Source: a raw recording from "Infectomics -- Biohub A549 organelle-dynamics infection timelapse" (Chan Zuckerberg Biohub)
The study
Live A549 human lung adenocarcinoma cells carrying fluorescent reporters are filmed by light-sheet and label-free microscopy, uninfected or infected with Zika virus (MOI 5), to follow organelles over time.

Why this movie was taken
It is one of 6 uninfected control fields, all in well A2 (no virus or vehicle added), for comparison with 30 Zika fields in other wells. It was not chosen for what it shows and may be uneventful. Fields of one well can overlap. Left panel: green = TOMM20 (mitochondria), magenta = pAL17 (viral infection reporter). From general knowledge, not the record, such sensors are anchored in the endoplasmic reticulum and move into the nucleus when cut by the viral protease. Right panel: label-free phase of the same field, one plane. 61 frames, 30 min apart, from 5 h to 35 h after the other wells were infected; 0.227 µm per pixel. Fluorescence is a projection that may not span the cells' whole depth, shown at fixed contrast with gamma 0.7; the brightest parts can saturate. No correction for bleaching, drift or focus.

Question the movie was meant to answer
Without virus, what do the mitochondria, the reporter's level and location, and the cells' shape and number do over 30 h?

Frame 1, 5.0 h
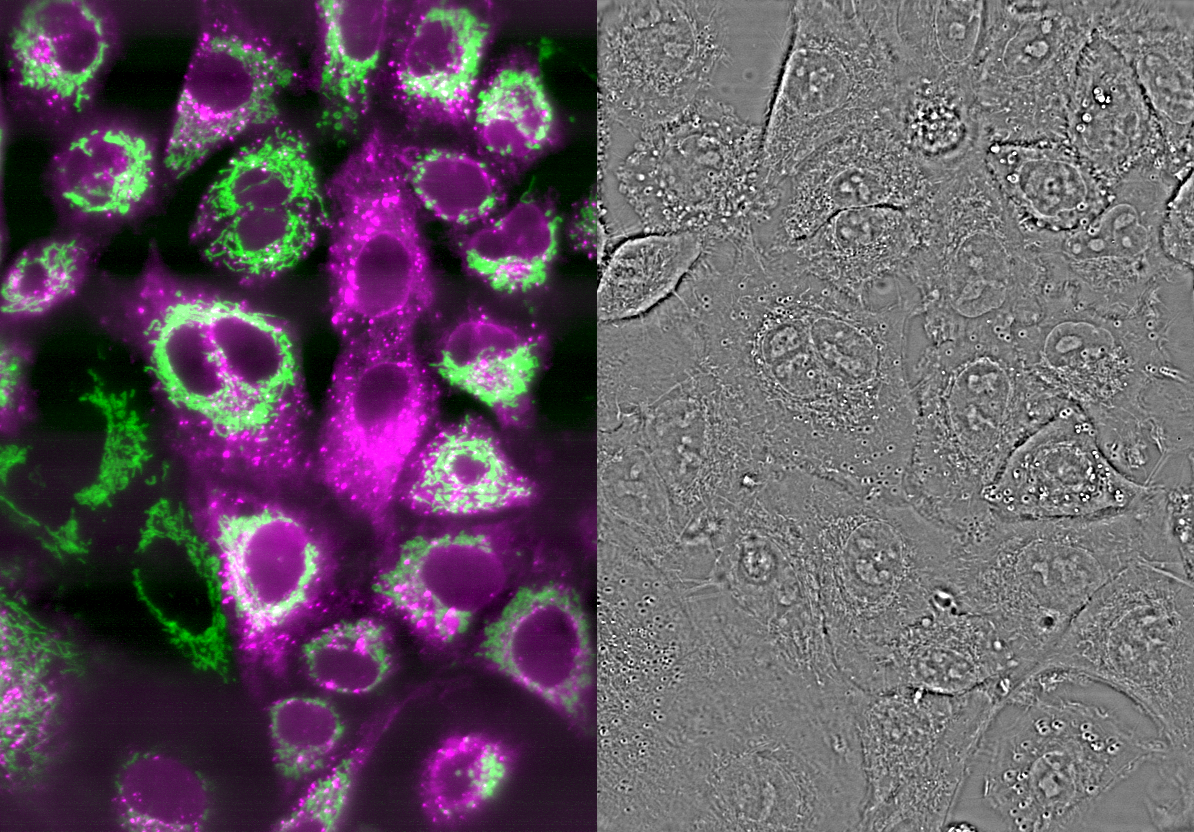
These are A549 cells, a lung adenocarcinoma line that grows as a flat epithelial-like sheet, left here without virus. TOMM20, a receptor of the outer-membrane protein import complex, outlines mitochondria that supply ATP and constantly fuse, divide and move along microtubules. The pAL17 sensor is probably held on the endoplasmic reticulum until a viral protease frees it to enter the nucleus. With no protease here, the movie tests how much both markers drift through ordinary growth, division and stress.

At the start the sheet is nearly confluent and looks healthy: cells are spread and attached, and phase shows intact nuclei with distinct nucleoli. Most cells keep threadlike mitochondria packed around the nucleus, without widespread fragmentation. pAL17 marks a cytoplasmic haze, bright puncta and, in some cells, the nuclear rim, which fits ER and nuclear-envelope membrane; the puncta may be aggregates or lysosomes. Several nuclei already hold diffuse reporter, so nuclear signal alone cannot mean infection.

Expression is uneven. Two neighbouring cells are rich in pAL17 with almost no TOMM20 signal, while others show mitochondria but scarcely any sensor, so each cell must be compared with itself. One large cell has two closely apposed nuclei, probably after failed cytokinesis. Some cells carry refractile vesicles, possibly lipid droplets or vacuoles.

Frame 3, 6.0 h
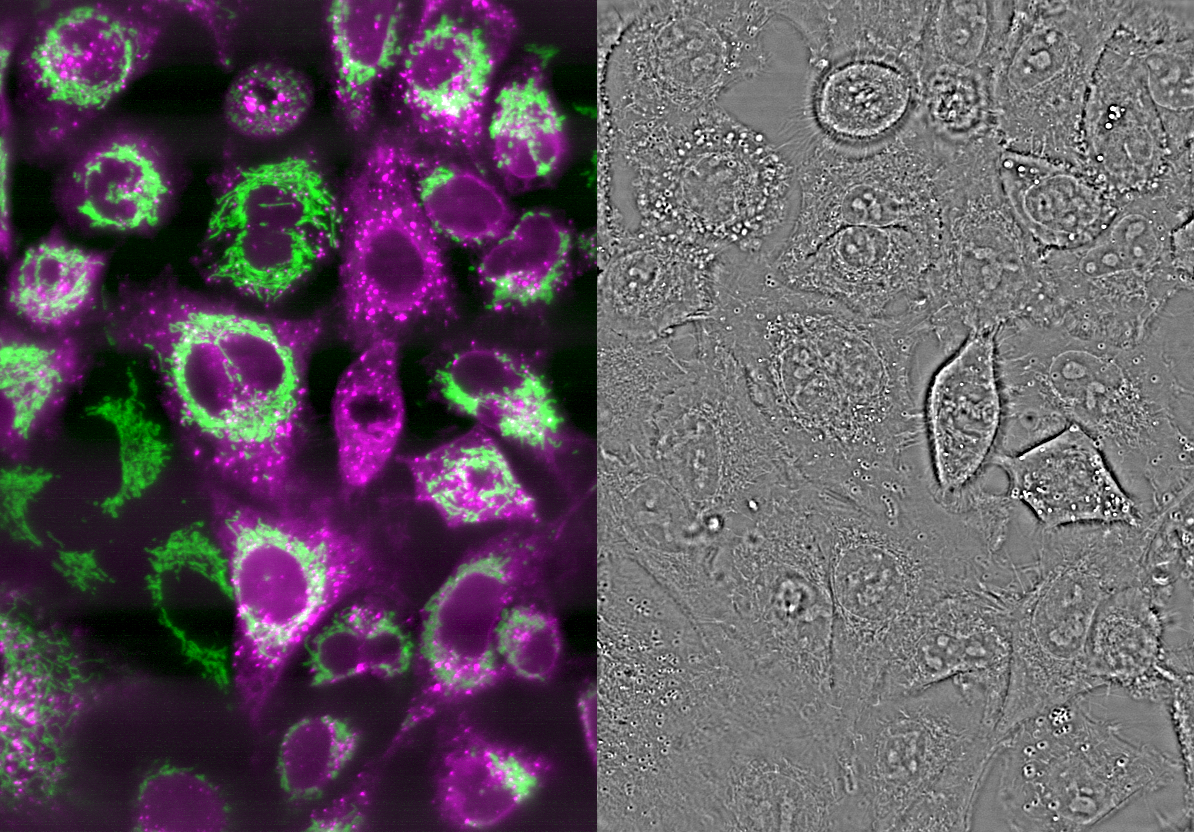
The sheet is proliferating. At the lower right, a spread cell drew in by 5.5 h and its nuclear pAL17 gave way to a dark, irregular core, probably condensed chromosomes excluding the sensor after nuclear-envelope breakdown. By 6.0 h a smaller cell sits there with diffuse reporter back in its nucleus. It is probably one daughter, with its sister at or beyond the field edge, so the nuclear signal can empty and refill without a viral protease.

Two more cells look mitotic. One at the top has rounded into a phase-bright ball with dim, mostly punctate TOMM20. The lower of the two pAL17-rich neighbours has narrowed to a spindle and lost its nuclear signal around a dark central bar, perhaps a metaphase plate. In other cells, CDK1 drives DRP1 to divide mitochondria at mitosis so that daughters share them, which could explain the puncta.

Elsewhere mitochondria remain threadlike, and the binucleate cell persists without rounding.

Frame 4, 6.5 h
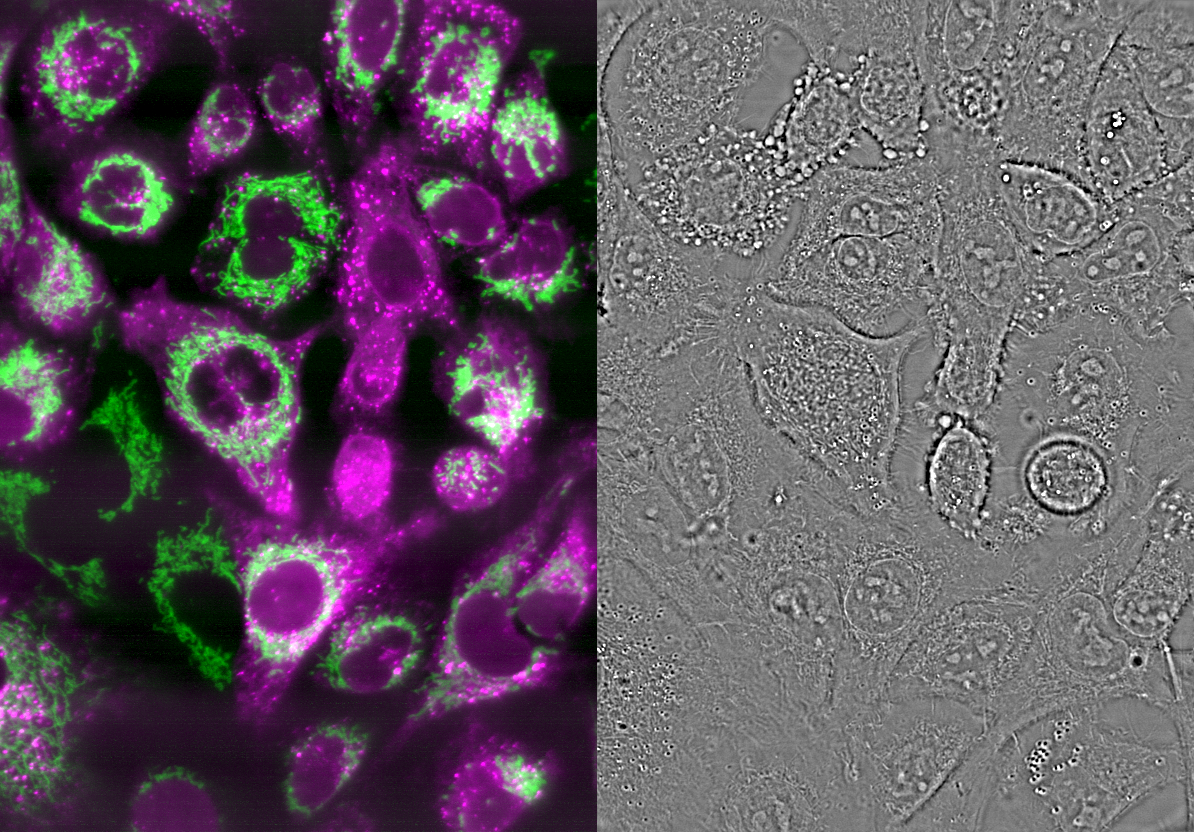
Two of the suspected mitoses have now produced daughters. The pAL17-rich spindle cell split across its dark bar into two cells lying end to end, which supports the metaphase reading. Its anaphase and furrowing therefore fitted within about 30 min. The upper daughter is already flattening, with a faint nuclear outline. The lower is still compact and brighter in pAL17, probably because its cytoplasm is thicker rather than because it made more sensor.

The rounded cell at the top is now a pair, each with a nucleus ringed by TOMM20-positive mitochondria. Refractile beads at their outer edges are probably cortical blebs or retraction remnants from respreading.

A third cell, angular at 6.0 h, has rounded into a ball beside the pAL17-rich pair. Its mitochondrial threads have become short, scattered rods, as expected if mitotic fission is dividing the network, although rounding also changes how it projects.

The binucleate cell has pulled in its margins to a tapered shape, but keeps both nuclei and its threadlike mitochondria, so it shows no clear mitotic entry.

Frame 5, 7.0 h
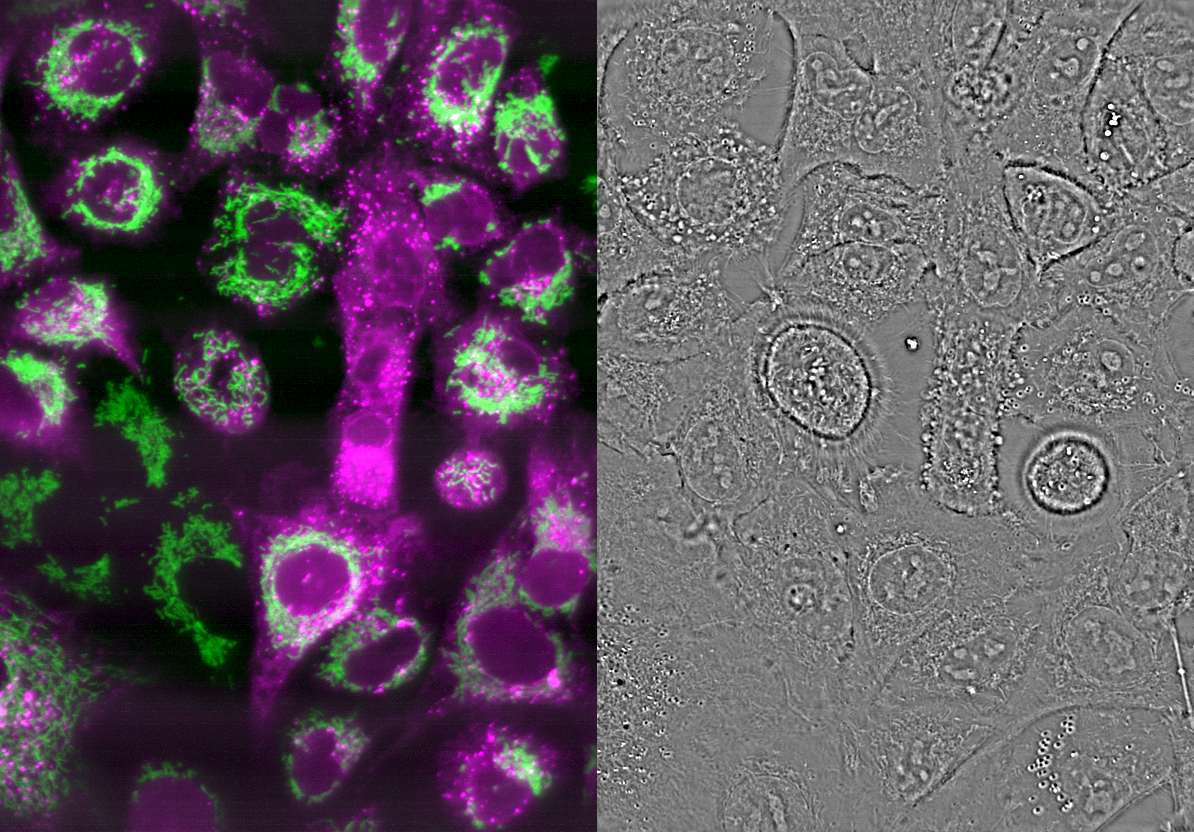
The binucleate cell has now rounded up, probably entering mitosis, so the drawing in of its margins at 6.5 h was likely the start of rounding. It is a phase-bright oval fringed with fine retraction fibres that keep it anchored. Neither nuclear outline remains, and mitochondria surround a small dark centre, perhaps condensed chromosomes. If both nuclei have entered together, their chromosomes may share one spindle or build a multipolar one. Its mitochondria have opened from a dense perinuclear mesh into separate, looping threads, longer than the short rods in the smaller rounded cell. That cell remains a ball without a furrow, so fission may be further along there.

The pAL17-rich daughters have respread end to end. The lower now has a rimmed nucleus dimmer than its bright cytoplasm, showing that the envelope has reformed and most sensor stays outside. The top pair has lost its blebs and flattened, with nucleoli visible again, as expected on return to interphase.

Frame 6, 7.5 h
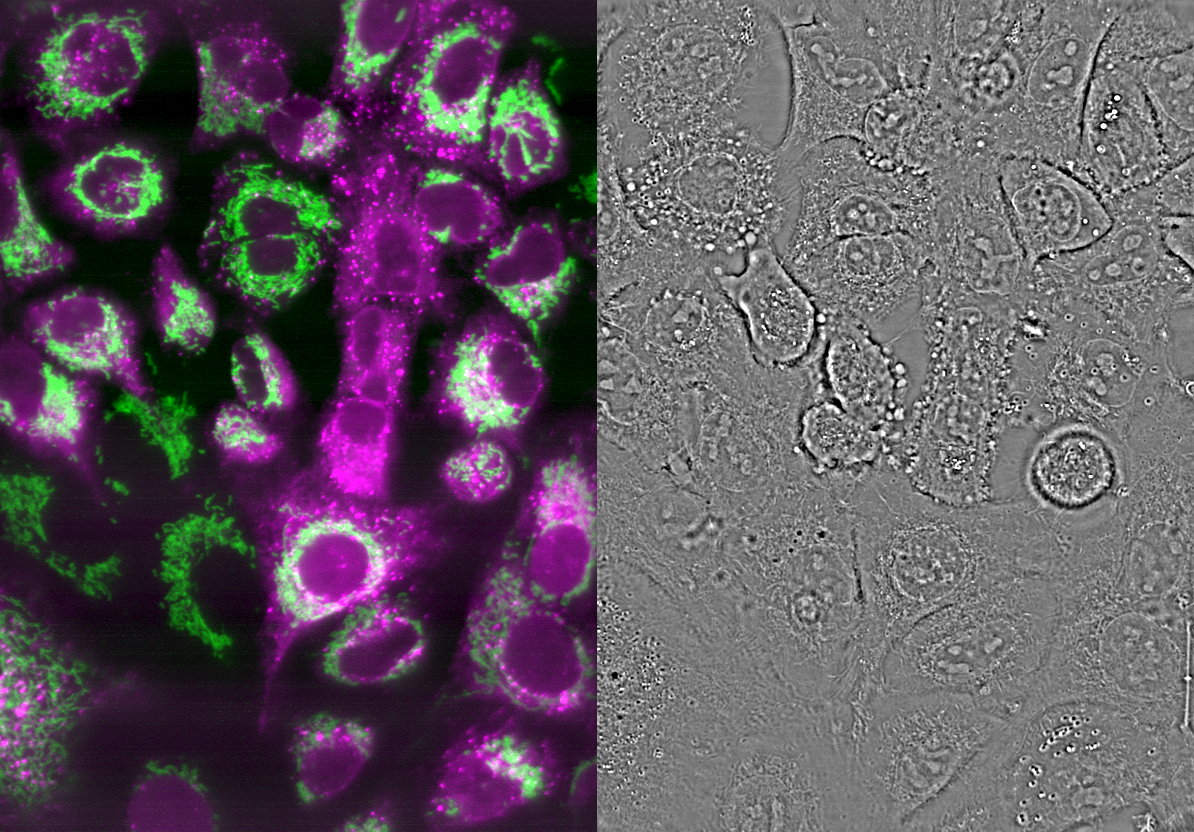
The binucleate cell has divided three ways, which supports the idea that its chromosomes met on a multipolar spindle. Within 30 min the single rounded cell has been replaced by three compact bodies: a pear-shaped one pulling away toward the upper left, and two still touching, with blebs along their outer edges. Two nuclei entering mitosis together probably brought in extra centrosomes, enough to build three poles, although a fourth daughter or incomplete abscission cannot be excluded. In other cells, such divisions usually share chromosomes unequally, so these daughters may stall, refuse or die.

All three inherited mitochondria. The looping threads are now packed into dense clusters, and in the middle daughter they flank an elongated region poor in pAL17, probably chromatin or a nucleus not yet refilled with sensor.

The smaller rounded cell remains a ball without a furrow, about an hour after rounding, so it has not divided. The pAL17-rich daughters keep spreading, with puncta becoming distinct in the lower one.

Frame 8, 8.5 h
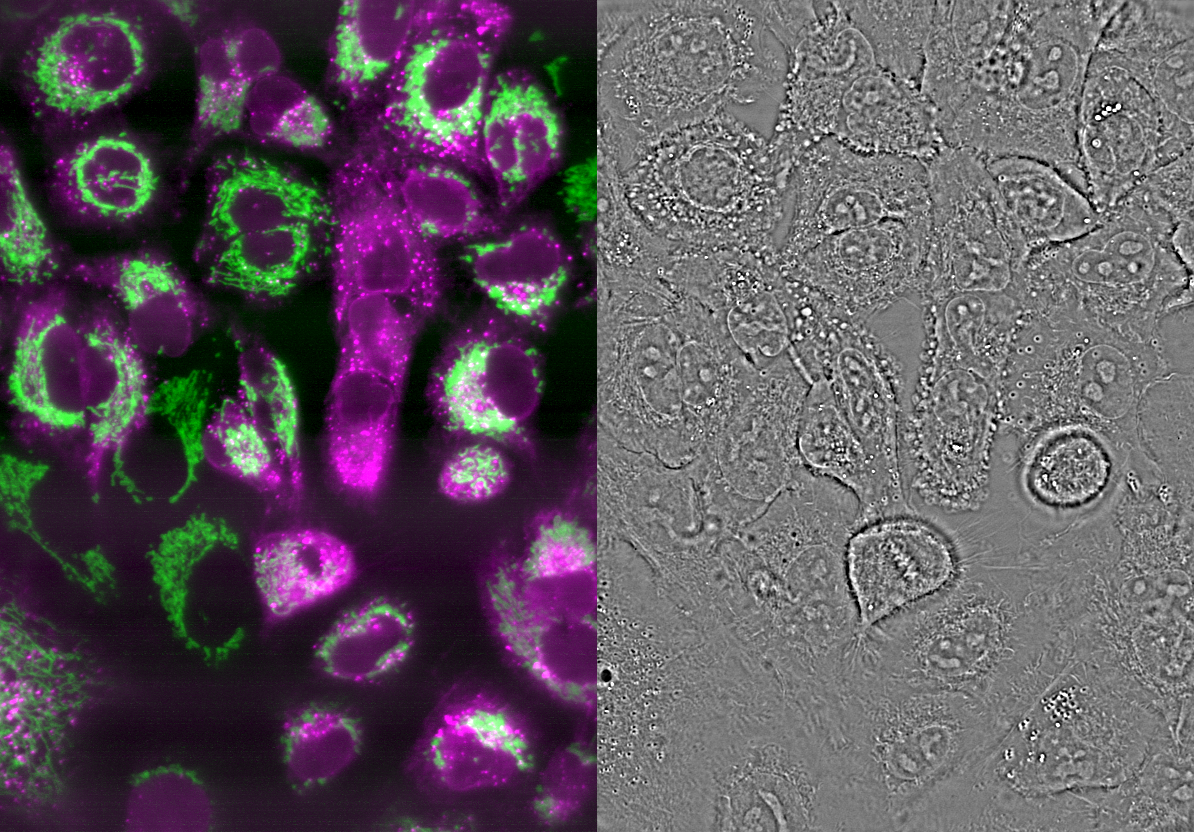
Another cell has entered mitosis: the one beside the lower end of the pAL17-rich daughters. At 7.5 h sensor filled its round nucleus. By 8.0 h that region held two dark lobes with a bright pAL17 strand between them, probably condensed chromosomes excluding sensor, with membrane or cytoplasm reaching between them. By 8.5 h the cell has rounded onto retraction fibres, with a central bar in phase that looks like a metaphase plate. Its brighter pAL17 mostly reflects a thicker cell.

The three-way daughters are all respreading, each with a nucleus holding diffuse sensor, so all have survived the first hour. A thin strand between the upper daughter and the lower pair may be an unresolved bridge.

Farther left, the nuclei of two neighbours have come to lie side by side with mitochondria on their outer flanks; overlap and fusion cannot be distinguished.

The smaller ball still has no furrow after about 2 h, which suggests mitotic arrest or non-mitotic rounding.

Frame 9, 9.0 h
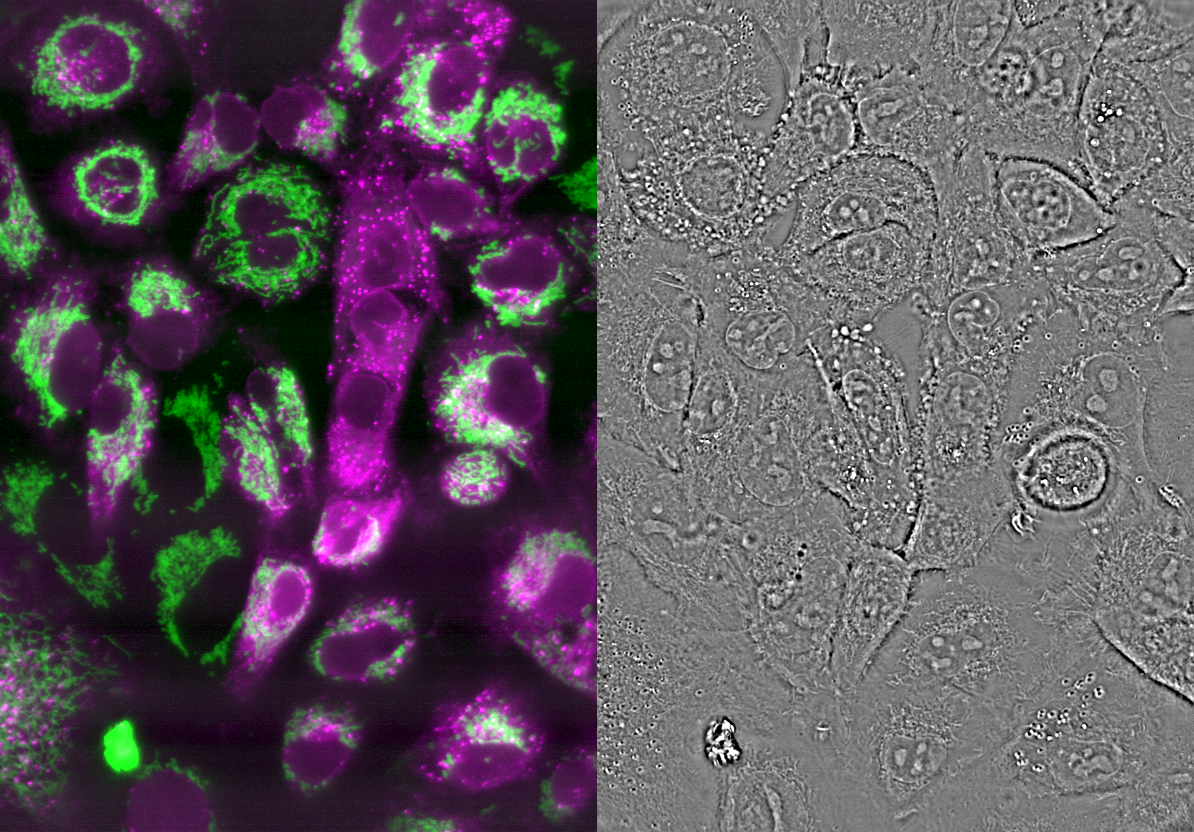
The cell in metaphase at 8.5 h has completed anaphase, cytokinesis and nuclear reassembly within one 30 min interval, which confirms that reading. Its daughters have moved apart and inherited mitochondria, which now wrap around their nuclei. The lower-left daughter has tapered as it respreads, and pAL17 already fills a well-bounded oval nucleus, so sensor re-enters soon after the envelope closes. The upper daughter is more compact, its nuclear region less sharply defined.

At the lower right, the large cell beside the field edge has entered mitosis. Its round, sensor-filled nucleus of 8.5 h has given way to a small dark core, probably condensed chromosomes, and its mitochondria have scattered.

The two left-hand neighbours whose nuclei lay together have slid apart, each taking its own mitochondria, so they were overlapping cells rather than a fused one.

All three daughters of the multipolar division survive. The lower pair is elongating, and the strand to the upper daughter is no longer visible, as if it had been cut or retracted.

The round cell still has no furrow after about 2.5 h, yet its mitochondria remain separate curved threads, which argues against advanced apoptosis. An intensely bright, refractile clump at lower left is probably a dead-cell fragment that settled there.

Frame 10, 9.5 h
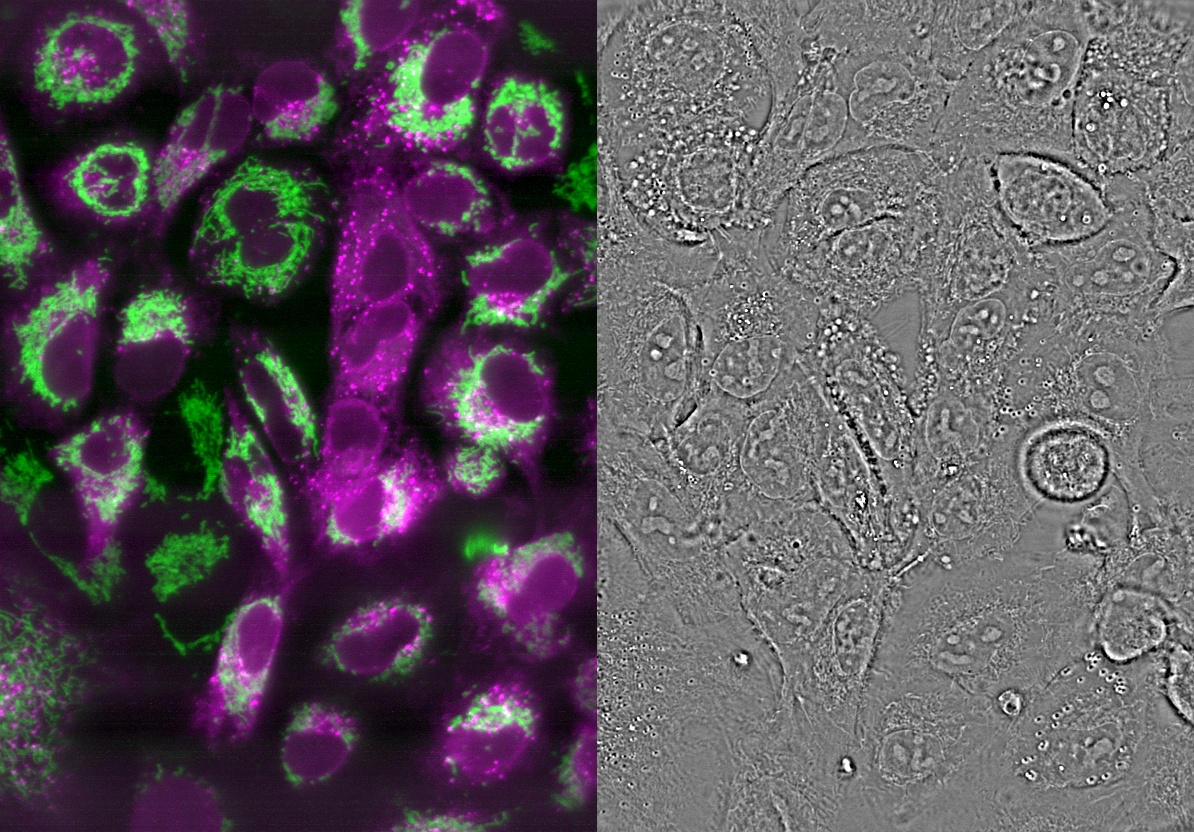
The cell that entered mitosis at the lower right has divided. Two phase-bright bodies now stand where it was, one tucked under a neighbour and one at the field edge, and the inner one holds dim, scattered mitochondria. The neighbour overlying it is in interphase and keeps its own sensor-filled nucleus.

The daughters born at 9.0 h are flattening back into interphase. The compact upper one has spread, and its pAL17 now fills a large, smooth nucleus while its mitochondria gather on one flank, so it has caught up with its sister. The sister has stretched further, with mitochondria drawn out along the cell behind a sensor-filled nucleus. The lower pAL17-rich cell has also dimmed and spread its puncta into a thinner layer that borders or overlaps the upper daughter, which supports thickness rather than synthesis as the source of its earlier brightness.

The lower pair from the three-way division has become two slender spindles with lengthwise mitochondria, probably as their cytoskeletons polarise and they crawl past each other.

The round cell, about 3 h in, still has no furrow and keeps threadlike mitochondria. The bright clump has left its place; a similar bright smear and refractile debris now lie beside the round cell, so it was probably loose and drifted.

